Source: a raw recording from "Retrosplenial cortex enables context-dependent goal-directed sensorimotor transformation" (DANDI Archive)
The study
Thirsty head-fixed mice learn to lick for water within 1 s of a 3 ms deflection of one whisker, rewarded only during one of two background noises (alternating every 20 trials); licking after a 10 ms tone is always rewarded. The authors image left dorsal cortex to study how context changes activity flow from sensation to movement.

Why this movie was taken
One of many sessions, not chosen for its content. Awake mouse, widefield jRGECO1a through the cleared skull (mouse line inferred): brighter means more population calcium; single cells unresolved. One dF/F panel, each pixel's 25th percentile subtracted, black -3.9%, white +10.1%; no haemodynamic, motion or bleaching correction, so blood volume also alters brightness. Anterior right, lateral up, midline along the bottom; top right corner is outside the brain and can flicker. 200 frames, 0-29.85 s, 15 raw frames averaged each (0.15 s); 27.8 µm pixels, enlarged 2x. Pink noise (whisker unrewarded). Events: 2.9 s whisker, first lick ~3.3 s, no water; 9.5 s tone, first lick ~9.9 s, water; 18.5 s no stimulus, no lick; 26.0 s whisker, no lick. Other movements unlisted. Approximate atlas positions (x from left, y from top, %): whisker S1 (36,42), whisker S2 (34,26), auditory (26,18), tongue/jaw S1 (61,41), tongue/jaw M1 (74,52), anterolateral motor (80,66), whisker M1/M2 (70,81), retrosplenial (43,90).

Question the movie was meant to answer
Where and when does cortical brightness change around whisker, tone and no-stimulus trials, and does it differ between trials with and without licking?

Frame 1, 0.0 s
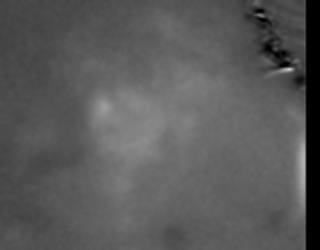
The left dorsal cortex of an awake, thirsty mouse is in its ongoing state, 2.9 s before the first listed stimulus, and its whisker area is already mildly active. Excitatory neurons probably supply most of the jRGECO1a signal: calcium enters when they fire, so each pixel reports the pooled activity of many cell bodies, dendrites and axons.

From other work, a whisker deflection travels through brainstem and thalamus to the barrels of whisker S1, then to whisker S2 and whisker motor cortex. A tone reaches auditory cortex, and licking engages tongue/jaw sensory and motor areas along with anterolateral motor cortex. The task asks whether the same whisker input goes on to drive licking. Pink noise is playing here, so a whisker lick earns nothing, while a tone lick still earns water.

Now a compact focus in or beside whisker S1 stands a few percent above its baseline, within a weaker patch spreading anteriorly and medially through somatosensory cortex. Frontal motor areas are more even and show no comparable focus. Unlisted whisking or facial touch could drive this, as could spontaneous cortical activity; one frame cannot separate them, and blood volume may shape the diffuse part. The cortex therefore does not meet the first whisker stimulus from silence.

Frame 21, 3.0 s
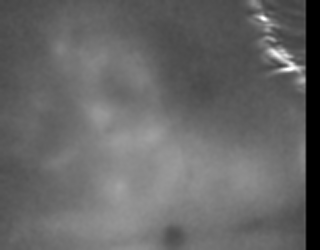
Cortex just anterior and lateral to whisker S1 is busy before the touch; about 0.1 s after the 2.9 s deflection, and before the first lick, activity spreads across medial and frontal cortex. A focus near tongue/jaw S1 at 2.7 s has shifted back toward whisker S1 by 2.9 s, at about 5%, so spontaneous firing or an unlisted facial movement is already under way. By 3.0 s it has faded. Whisker S1 rises from about 0 to 3%, with a compact peak near 4%, and medial parietal, retrosplenial and frontal cortex near whisker M1/M2 and anterolateral motor cortex rise to 3–4%. Tongue/jaw S1 stays near 1%, as expected if licking has not begun.

This fits touch-evoked input: in a related delayed-lick task, a whisker deflection first excited whisker S1 and S2, then motor, parietal and limb/trunk cortex (PMC8285666). Here it is probably mixed with whisking, arousal or lick preparation, and the order of areas is not resolved. Whisker S1 alone is weak evidence, because a similar focus appeared there at 2.0 s. Spontaneous activity kept shifting beforehand: at 1.5–1.7 s frontal and tongue/jaw cortex dipped while posterior, probably visual, cortex rose. Slight brain motion could inflate the broad rise.

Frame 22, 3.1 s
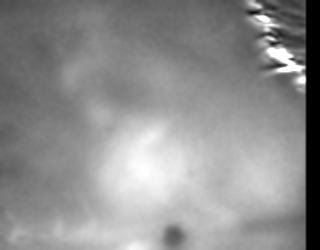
Within one 0.15 s step, medial cortex becomes strongly active just before the listed first lick (~3.3 s). The peak lies medial and anterior to whisker S1, probably in hindlimb and trunk S1 and adjoining motor cortex, climbing from roughly 4% to over 9%. A second, weaker rise covers frontal cortex near anterolateral motor and whisker M1/M2, and the retrosplenial midline also brightens. The whisker S1 focus barely changes, so the activity now extends well beyond a touch response.

Tongue/jaw S1 and nearby lateral cortex also rise from their low, but only to a middling level. The mouse is probably shifting its body or limbs as it prepares to lick, combining motor commands with returning body sensation; without video, arousal or whisking remains possible. A blood-volume response usually takes longer, so calcium is the likelier source, though the abrupt change at the brain's edge suggests that motion may contribute.

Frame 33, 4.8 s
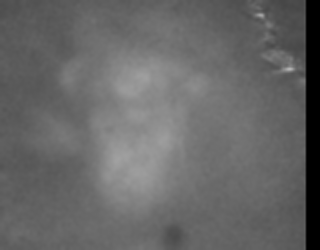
At about the first lick (~3.3 s), orofacial S1, frontal and limb/trunk cortex are active together, probably because lick commands, mouth contact and body movement coincide. Limb/trunk cortex reaches the 10.1% display ceiling at 3.3 s, and the band through tongue/jaw M1 and anterolateral motor cortex peaks near 7%. A focus just behind and lateral to tongue/jaw S1 is already clear then and intensifies to over 8% by 3.8 s, when a second lights up close to tongue/jaw S1 itself, as expected if mouth contact feeds back to sensory cortex. Frontal and orofacial activity fades to about 3% by 4.2 s. Licking has probably slowed or stopped without water, though later licks are unlisted.

Limb/trunk cortex behaves separately: it weakens by 3.8 s, surges again within 0.15 s, stays high to 4.2 s and declines by 4.8 s. This second burst probably reflects another body or limb movement, so the earlier peak need not have been lick preparation. A small focus between auditory cortex and whisker S1 stays lit from 3.3 to 4.7 s without a listed sound, perhaps driven by the movement or by self-made sound. The whisker S1 focus fades by 3.5 s. Slower blood-volume changes may contribute to the final dimming.

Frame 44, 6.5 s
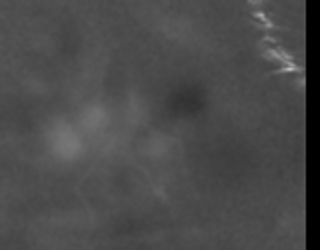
With no listed stimulus or lick, the cortex produces another wave of its own activity and then falls quiet, probably following unlisted whisking, facial or limb movements, or an internal shift in arousal. Medial limb and trunk cortex outlasts its lateral neighbours, still modestly active at 5.4 s when lateral somatosensory cortex has dimmed. Activity then rebuilds from 5.7 s and by 6.2 s peaks in and around whisker S1 and in lateral somatosensory cortex toward tongue/jaw S1, with a weaker frontal band near tongue/jaw M1. Whisker S1 thus reaches about 5% without a listed deflection, so its level alone cannot identify a touch.

By 6.5 s most of this has collapsed, leaving a posterior focus, probably visual cortex, and a weaker one behind whisker S1. Tongue/jaw S1 drops slightly below baseline. A fall within 0.3 s suggests firing stopped and calcium was cleared; inhibition could contribute, and delayed blood-volume absorption could deepen the dip.

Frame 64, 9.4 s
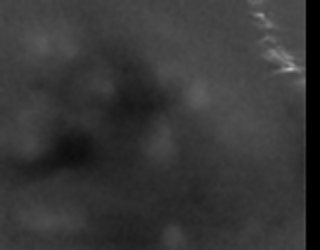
The cortex passes activity between several regions with no listed stimulus, then drops into its lowest state so far at about tone onset (9.5 s). A broad lateral somatosensory to frontal rise at 6.9 s gives way at 7.2 s to a strong burst, nearly 7%, just anterior and lateral to whisker S1, with an arm through whisker S1. It collapses within 0.15 s, leaving by 7.5 s a focus at whisker S1 and a separate medial parietal one. Posterior, probably visual, cortex leads at 8.0 s.

By 8.4 s a band spanning tongue/jaw S1 and M1 lights up, then fades by 8.6 s. A separate burst follows at 8.9 s, joining S1 anterior and lateral to whisker S1 with tongue/jaw S1, and narrows to tongue/jaw S1 by 9.0 s. Unlisted jaw movements or licks probably drive these, so orofacial activity alone does not identify a task lick.

By 9.4 s that focus is faint, while posterior cortex and somatosensory cortex anterior to whisker S1 fall below baseline, probably as firing pauses together; absorption by increased blood volume could deepen this. A weak patch near auditory cortex predates the tone, so no tone response is evident yet.

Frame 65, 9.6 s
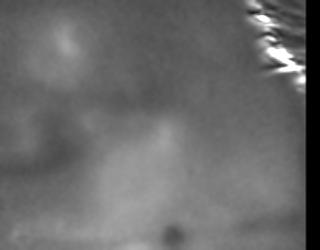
The auditory cortex now responds to the tone: about 0.1 s after onset, a compact focus in or just beside it reaches roughly 5%, within a weaker halo, where only a faint patch stood at 9.4 s. Sound probably arrives through the auditory thalamus and drives local excitatory neurons. Whisker S1 shows no matching focus, as expected without a deflection.

Medial parietal and limb/trunk cortex rises just as fast, from below baseline to about 4–5%, along with the retrosplenial border and, more weakly, frontal cortex. A similar medial rise followed the whisker stimulus at 3.0 s, so it probably reflects something shared, such as orienting, arousal, body movement or lick preparation, rather than touch itself. Tongue/jaw S1 has no distinct focus, consistent with licking not starting until ~9.9 s.

The abrupt change beyond the brain's edge, as at 3.0–3.1 s, suggests that the mouse has already started to move, and motion could inflate the cortex-wide lift; the localised auditory focus is harder to explain that way.

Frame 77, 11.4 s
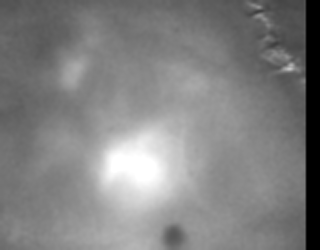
Before the rewarded lick, limb/trunk and frontal cortex surge together, then activity shifts to orofacial cortex as the mouse drinks, and a more powerful medial burst follows. At 9.8 s, just ahead of the first lick (~9.9 s), limb/trunk cortex peaks near 8% and the band through tongue/jaw M1 and anterolateral motor cortex reaches 5–6%, much as just before the 3.3 s lick. This probably combines lick commands with arousal or body movement. The auditory focus weakens by 9.9 s and is gone by 10.2 s, as expected after a 10 ms tone.

A focus just behind and lateral to tongue/jaw S1 lights up at about the first lick, peaks near 7% at 10.2 s and persists to 10.8 s, somewhat longer than after the unrewarded lick, probably because drinking prolongs licking. Meanwhile, posterior cortex dims through reduced firing or increased blood volume.

Limb/trunk cortex subsides to about 4% by 10.2 s, surges again at 11.1 s and reaches the 10.1% display ceiling by 11.4 s, probably through a postural or limb movement. The focus between auditory cortex and whisker S1 returns with this burst, as it did with the limb activity at 3.3–4.7 s, so body-related input is more likely than a sound of the task.

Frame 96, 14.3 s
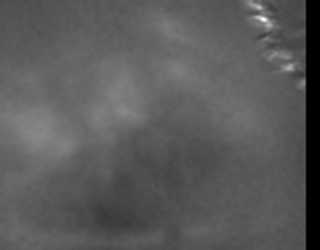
Limb and trunk cortex keeps firing in bursts for nearly 3 s after the lick-related activity fades, then falls silent, so this is probably a bout of body or limb movement rather than drinking itself. Activity spreads anteriorly and laterally at 11.8 s, eases by 12.3–12.9 s, exceeds the display ceiling again at 13.3 s and weakens by 13.8 s. Lateral somatosensory cortex is moderately raised from 12.3 s, perhaps from facial movement. Edge glints strengthen too, consistent with movement, although brain displacement may distort fine detail.

The focus medial to auditory cortex dims and partly recovers with these bursts, suggesting body-related input or self-made sound.

By 14.3 s limb/trunk and frontal-medial cortex has dropped to about baseline, with its lowest point slightly below near retrosplenial cortex. Firing has probably stopped and calcium cleared, while increased blood volume may deepen the dip. Posterior, probably visual, cortex and whisker S1 remain a few percent up, so the quieting is regional.

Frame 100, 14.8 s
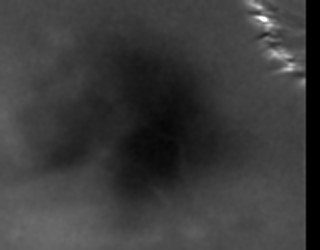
Somatosensory cortex fires in brief, separate local bursts and then falls silent almost everywhere, with no listed stimulus or lick. At 14.4 s a weak focus, probably forelimb S1, appears anterior to whisker S1 and fades within 0.15 s. By 14.6 s whisker S1 and the strip anterolateral to it reach about 6–7%, then largely collapse by 14.7 s. Unlisted whisking or facial touch could drive this, as could spontaneous activity. Posterior, probably visual, cortex stays active independently until 14.7 s.

By 14.8 s one continuous low spans whisker, limb and orofacial S1, deepest in limb cortex at about −3%, the lowest state so far; the posterior focus has gone too. Such a rapid, shared drop suggests neurons paused together, as in the "down" phases known from quiet wakefulness. Increased blood volume after the long limb burst may deepen it, but would not normally change this fast. Retrosplenial and posterior medial cortex stay near or slightly above baseline, so the pause is not cortex-wide.

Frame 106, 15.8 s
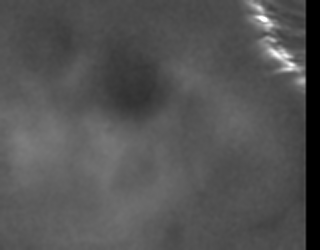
Somatosensory cortex first sinks deeper into its pause, then switches back on within about 0.5 s, from its surroundings inward, with no listed stimulus or lick. By 15.2 s the low passes the −3.9% display floor in S1 between whisker and tongue/jaw areas, with a weaker arm into frontal motor cortex. Posterior, probably visual, cortex is already rising then, so the pause remains regional.

Recovery begins at 15.3 s in frontal-medial cortex. By 15.6 s a band along the lateral and anterior side of tongue/jaw S1, reaching toward tongue/jaw M1, stands a few percent up, then fades. Limb cortex recovers as well, leaving by 15.8 s only a shallow low just anterior and lateral to whisker S1, and a fainter one near auditory cortex.

Neurons probably resumed firing together, as when a "down" phase ends, perhaps through thalamic or neighbouring cortical input; an unlisted facial movement could explain the frontal band. The rapid rebound argues against blood volume as the main cause of the low.

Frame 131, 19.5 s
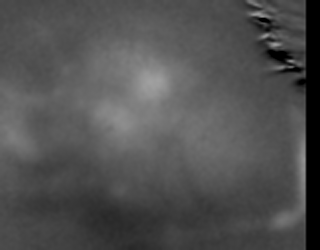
The cortex passes through a no-stimulus trial (18.5 s) while activity keeps alternating between regions, without the limb/trunk surge that preceded both licks. By 16.4 s a band of about 5% runs from the lateral side of tongue/jaw S1 to tongue/jaw M1, while visual and retrosplenial cortex sink, to between −3 and −4% by 16.7 s. At 17.6 s a burst of about 6% spans tongue/jaw S1 and S1 toward whisker S1; it breaks up by 17.7 s and returns beside tongue/jaw S1 at 17.9 s as limb cortex dips. At 18.3 s whisker S1 and its surroundings pause and a weaker orofacial-to-frontal band remains. All this precedes 18.5 s, so unlisted jaw movement or spontaneous firing probably drives it.

At 18.6 s whisker S1 reaches about 3–4% without a deflection and the brain's edge flickers, so the mouse has probably moved. Visual cortex leads at 18.8 s, above 4%. At 19.1–19.2 s orofacial, frontal and forelimb cortex rise together, but only by 2–3%, while the limb/trunk area stays below 1.5%, which supports linking its larger rise after the whisker and tone to arousal or movement.

At 19.5 s two foci, one at whisker S1 and one anterior and lateral to it, reach about 4–5%, probably from whisking or facial touch, while retrosplenial cortex dips.

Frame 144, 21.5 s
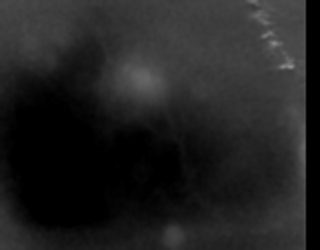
Somatosensory cortex fires a strong local burst with no listed stimulus or lick, and within about 2 s much of the hemisphere falls silent. The focus anterior and lateral to whisker S1 doubles within 0.15 s to nearly 9% at 19.7 s, extends to tongue/jaw S1 by 19.8 s and recurs at about 7% at 20.1 s, as posterior, probably visual, cortex rises too. By 20.4 s activity broadens into whisker and limb S1, with an arc along retrosplenial cortex; unlisted facial movement could drive this.

Quieting begins unevenly: posterior and retrosplenial cortex dim by 20.7–20.9 s, and S1 just lateral to whisker S1 pauses by 21.1 s while an orofacial-to-frontal band holds about 4% at 21.0 s, then fades. The main fall comes within one 0.15 s step: by 21.5 s visual, parietal and limb cortex have sunk to about −3.9%, the broadest low so far, while S1 anterior and lateral to whisker S1 is weakly active again.

Neurons probably stopped firing together, now including visual cortex, which was active during the 15.2 s low. The speed argues against blood volume, and the steady brain edge against motion.

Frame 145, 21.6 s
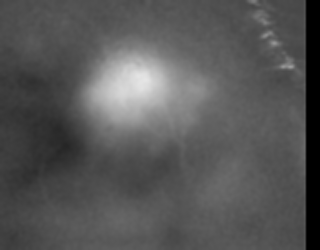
The broad pause breaks within one 0.15 s step, as somatosensory cortex fires a strong local burst with no listed stimulus or lick. The burst grows where S1 was already weakly active, just anterior and lateral to whisker S1, climbing from about 2% to over 8%. Whisker S1 itself joins it, from about −2% to 6%, and a weaker shoulder reaches cortex lateral to tongue/jaw S1.

Limb, retrosplenial and much of visual cortex only return to near baseline, leaving a residual low of about −2% at the posterior parietal–visual border. Unlike the 15.2–15.8 s recovery, which closed inward on S1, this one is led by S1.

Whisker or facial input through thalamus probably restarted local excitation, or firing resumed spontaneously as a "down" phase ended. Calcium explains this speed better than blood volume, and the brain's edge holds steady, so motion is not needed to explain it.

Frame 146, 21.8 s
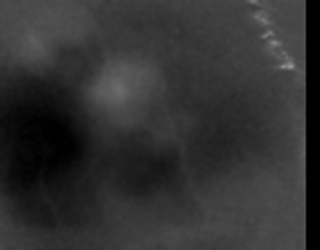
The cortex slips back into its pause within one 0.15 s step, so the 21.6 s burst interrupted the silence rather than ending it. Posterior parietal and visual cortex, where a residual low had persisted, falls furthest, close to the −3.9% floor. Limb cortex drops to about −2.5% and tongue/jaw S1 to about −1.4%.

The S1 burst collapses too: its peak anterior and lateral to whisker S1 falls from over 8% to near baseline, leaving about 2% closer to whisker S1. Retrosplenial and frontal-medial cortex and the area near auditory cortex stay near or just below baseline, so the quieting is again uneven.

Strong local firing probably recruited inhibition, or simply failed to spread and hold; in awake resting mice, inhibitory interneurons can push cortex from active "up" to silent "down" states (PMC5444901). The fall is faster than jRGECO1a usually releases calcium (half-decay about 0.39 s in mouse visual cortex, PMC4846379), so its speed is not fully explained. Slow blood-volume change cannot easily account for it, and the steady vessels and brain edge argue against motion.

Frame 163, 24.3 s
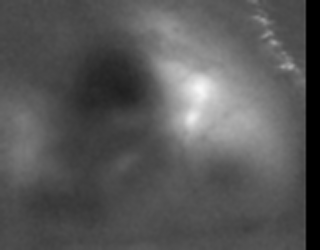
The cortex keeps dropping into and out of its pause, then fires a strong orofacial burst, with no listed event. Orofacial and frontal cortex lift briefly at 21.9 s, but at 22.1 s silence returns to visual, somatosensory and frontal cortex, near −4% at visual cortex and beside whisker S1. By 22.2 s visual cortex recovers and retrosplenial cortex rises, leaving S1 and orofacial cortex low; they sink to about −3.4% again at 22.5 s.

S1 and limb cortex then take turns. S1 between whisker and tongue/jaw areas reaches about 5% at 22.6 s as limb cortex dips; limb cortex is mildly up at 23.4 s as tongue/jaw S1 dips; a weaker S1 focus returns by 23.9 s. At 24.0 s tongue/jaw, frontal and forelimb cortex pause together at about −3%.

The burst starts from that low: tongue/jaw S1 is up within 0.15 s, and by 24.3 s two foci flanking it reach about 9%, within a broad band through tongue/jaw M1 and lateral orofacial cortex. An unlisted lick or jaw movement is probable, though rebound firing remains possible. S1 between whisker S1 and S2 stays at about −2%, perhaps through inhibition or a local pause that outlasts the others. Activity near auditory cortex at 22.2 and 23.9 s has no listed tone.

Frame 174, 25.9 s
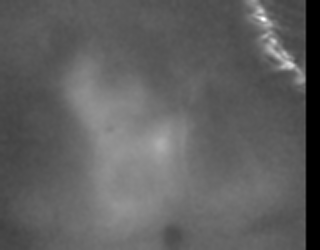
Orofacial cortex fires in repeated bursts with no listed lick, then falls quiet as activity moves to medial somatosensory cortex around the 26.0 s whisker deflection. The two foci flanking tongue/jaw S1 and the frontal band hold through 24.6 s, collapse by 24.9 s, return by 25.2 s with a separate whisker S1 focus, and fade by 25.4 s. At 25.5 s a focus lights up anterior and lateral to whisker S1, and by 25.6 s the burst spans from there to tongue/jaw S1 at about 9%, with activity beside whisker S1. Unlisted jaw or whisker movement probably drives this recurrence. Mouse licking usually repeats several times per second, so these bursts are too widely spaced to be single licks.

Within 0.15 s the orofacial burst collapses, and by 25.9 s it stands at 1–2%, while whisker S1, limb/trunk and medial parietal cortex stand at 3–5%, peaking probably in limb S1. A body movement could explain this, and a brief flare at the brain's edge suggests motion. This averaged frame may just catch the deflection, so a touch contribution is possible, but no sharp whisker S1 response is evident.

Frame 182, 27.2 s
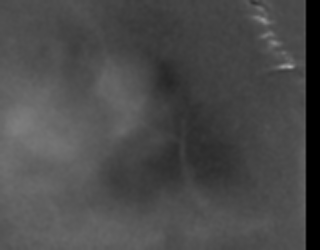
Whisker S1 now shows a good candidate touch response, but the activity does not grow into the medial surge that preceded the 3.3 s lick. About 0.1 s after the 26.0 s deflection, the posterior edge of whisker S1 sharpens to about 5%, where the compact 3.0 s focus stood, with an arm toward S2 and auditory cortex. This fits touch arriving through thalamus, although whisker S1 as a whole is no brighter than at 25.9 s.

Limb cortex meanwhile declines from about 3.5%. By 26.4 s the touch focus has faded and another appears anterior and lateral to it. A weak frontal patch and, at 26.6 s, a modest tongue/jaw S1 focus are brief, and both areas are quiet by 26.7 s. The touch signal may therefore have reached beyond S1 without recruiting sustained lick-related activity; one trial of each kind cannot prove this.

At 27.0 s whisker S1 and its anterior-lateral border burst again to about 6%, while tongue/jaw M1 and anterolateral motor cortex sit just below baseline. This is too late for a direct touch response, so whisking or spontaneous firing is likelier. By 27.2 s the burst collapses, limb and frontal cortex sink to about −1%, with a deeper low behind tongue/jaw S1, and visual cortex leads.

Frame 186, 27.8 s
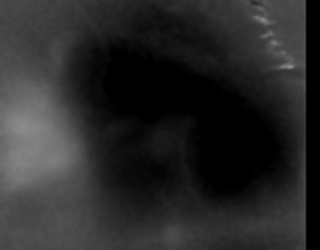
Somatosensory and frontal motor cortex fall silent together while visual cortex keeps firing, about 1.8 s after the whisker deflection and with no listed lick. The pause starts as small local lows. By 27.3 s S1 anterior and lateral to whisker S1 dips along with frontal cortex, and by 27.4 s the low has moved to whisker S1. Brief weak foci, probably in forelimb and limb S1 and then beside tongue/jaw S1, still flicker at 1–3%.

Between 27.6 and 27.8 s these lows merge: whisker S1, tongue/jaw S1 and M1 pass the −3.9% floor, and limb cortex reaches about −3%. Probably, visual cortex has meanwhile climbed to 3–4%, with a steep border against the low.

This repeats the regional pause of 15.2 s on a larger scale, so a shared sensorimotor "down" phase, perhaps from reduced thalamic drive, is likely. The final drop is fast for jRGECO1a decay and blood volume alike. The steady edge and vessels give little support to motion, so its speed remains partly unexplained.

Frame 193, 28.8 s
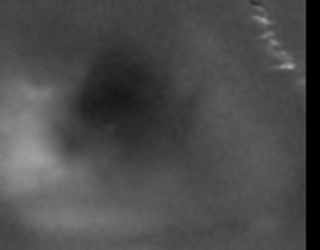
Sensorimotor cortex emerges from its pause in fits and starts, with no listed event. At 27.9 s whisker S1, parietal and retrosplenial cortex rebound to about baseline, leaving orofacial, lateral S1 and part of limb cortex low. By 28.1 s silence returns from lateral S1 to frontal motor cortex, now with retrosplenial cortex, and visual activity shrinks to a small remnant. It lifts partly at 28.2 s and a shallower version is back by 28.5 s. Frontal cortex then recovers by 28.7 s; by 28.8 s a low of about −2.5% remains at whisker S1 and just lateral, while visual cortex reaches about 5% and retrosplenial cortex is slightly raised.

Neurons are probably firing and pausing in slow fluctuations, like the strong 1–5 Hz activity known from barrel cortex of awake mice that are not whisking (PMC6063730), so the 27.8 s drop may be one trough rather than one sustained "down" phase. Frame-to-frame swings are too fast to time here and for indicator decay alone. Blood volume is an unlikely main cause, because the same areas in a calcium-insensitive control mouse of this study fell by no more than about 2% between frames. The steady edge argues against motion.

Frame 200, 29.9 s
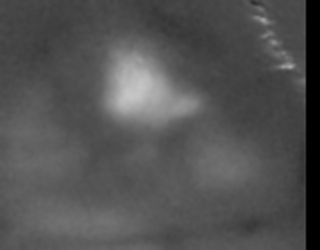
Sensorimotor cortex keeps alternating between firing and pausing, and the movie ends with a strong S1 burst, with no listed event nearly 4 s after the last deflection. By 28.9 s a focus of about 3% appears anterior and slightly lateral to whisker S1. It grows and spreads medially into limb S1 by 29.4–29.6 s, then activity concentrates at whisker S1 by 29.7 s, at nearly 5%.

Tongue/jaw S1 and neighbouring frontal cortex fall silent near the display floor at 29.1 s, return to about baseline by 29.4–29.6 s, and drop again by 29.7 s, so neighbouring sensorimotor areas pause at different times.

By 29.9 s whisker S1 and cortex anterior and lateral to it reach about 6–7%, with an arm to tongue/jaw S1 and a weak frontal patch between anterolateral motor cortex and whisker M1/M2, while visual cortex fades. Whisking or facial touch, or rebound firing after a "down" phase, could drive this. Again, whisker S1 brightness alone cannot identify a task touch.

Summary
Sensory cortex receives touch and sound through thalamus and can recruit motor areas that drive licking; moving then sends sensation back to cortex. Here, this exchange rode on strong ongoing activity. After the 2.9 s whisker deflection, whisker S1 and medial cortex rose by 3.0 s, and limb/trunk and frontal cortex surged at 3.1 s. Orofacial S1 joined at about the first lick (3.3 s) and stayed active to about 4 s. The 9.5 s tone activated auditory and medial cortex by 9.6 s; limb/trunk and frontal cortex surged at 9.8 s, orofacial activity followed at 9.9–10.8 s, then limb bursts at 11.1–13.5 s, probably from body movement.

Later, local S1 and orofacial bursts alternated with pauses, deepest at 15.2, 21.5, 22.1 and 27.8–28.1 s, probably reflecting synchronised changes in firing. The 18.5 s no-stimulus trial showed no limb/trunk surge. The 26.0 s deflection brought a brief whisker S1 focus without sustained lick-related activity. The movie ended with another S1 burst at 29.9 s.

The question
Partly. In both lick trials, limb/trunk (8–10%) and frontal cortex (5–7%) surged just before the first lick (3.1, 9.8 s), and orofacial S1 followed at or after it (3.3–4.0, 9.9–10.8 s). Only the tone gave a compact auditory focus (9.6 s). Both deflections brought a compact whisker S1 focus in the same place about 0.1 s later (3.0, 26.1 s), but in the no-lick trial limb cortex declined and frontal and tongue/jaw activity was brief (26.4–26.6 s). After 18.5 s, orofacial and frontal cortex rose by only 2–3% (19.1–19.2 s).

Lick and no-lick trials therefore differ, but there is one of each whisker outcome, prior activity differed, and local patterns like these arose without listed events (6.2, 24.3 s). Two other mice of the study show a similar medial rise before licks, whereas one lick in another session of this mouse shows little, so it may report arousal or body movement more than the lick itself. Sampling at 0.15 s cannot order the areas, and pink noise alone cannot test context.

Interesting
1. Sensorimotor cortex paused while visual cortex stayed active (15.2, 27.8 s), yet visual cortex joined the 21.5 and 22.1 s lows. Pauses may be regional "down" phases that change how touch is handled. Moderately sure of the pattern, less of the cause: some areas fell by 5–8% between frames, faster than jRGECO1a decays (half-decay about 0.39 s, PMC4846379), although the same areas in one calcium-insensitive control mouse fell by no more than about 2%. Test: record spikes and field potentials in S1 and visual cortex, with faster imaging, pupil and blood volume, and deliver deflections during pauses.

2. Two foci flanking tongue/jaw S1, with a frontal band, rose out of a pause at 24.2–24.3 s and recurred to 25.2 s without a listed lick, while S1 between whisker S1 and S2 was low at first. This could be unlisted jaw movement, with competition between face areas. Moderately sure of movement, unsure of competition. Test: jaw video, lick sensor, and local silencing.

3. Limb/trunk cortex burst repeatedly after water (11.1–13.5 s), outlasting orofacial activity, and a small focus between auditory cortex and whisker S1 rose and fell with it, as it had at 3.3–4.7 s. This may reflect posture or grooming, with the focus driven by body input or self-made sound. Fairly sure that the two go together, less of the cause, as motion may contribute. Test: limb video, microphone, and rewarded versus omitted water.

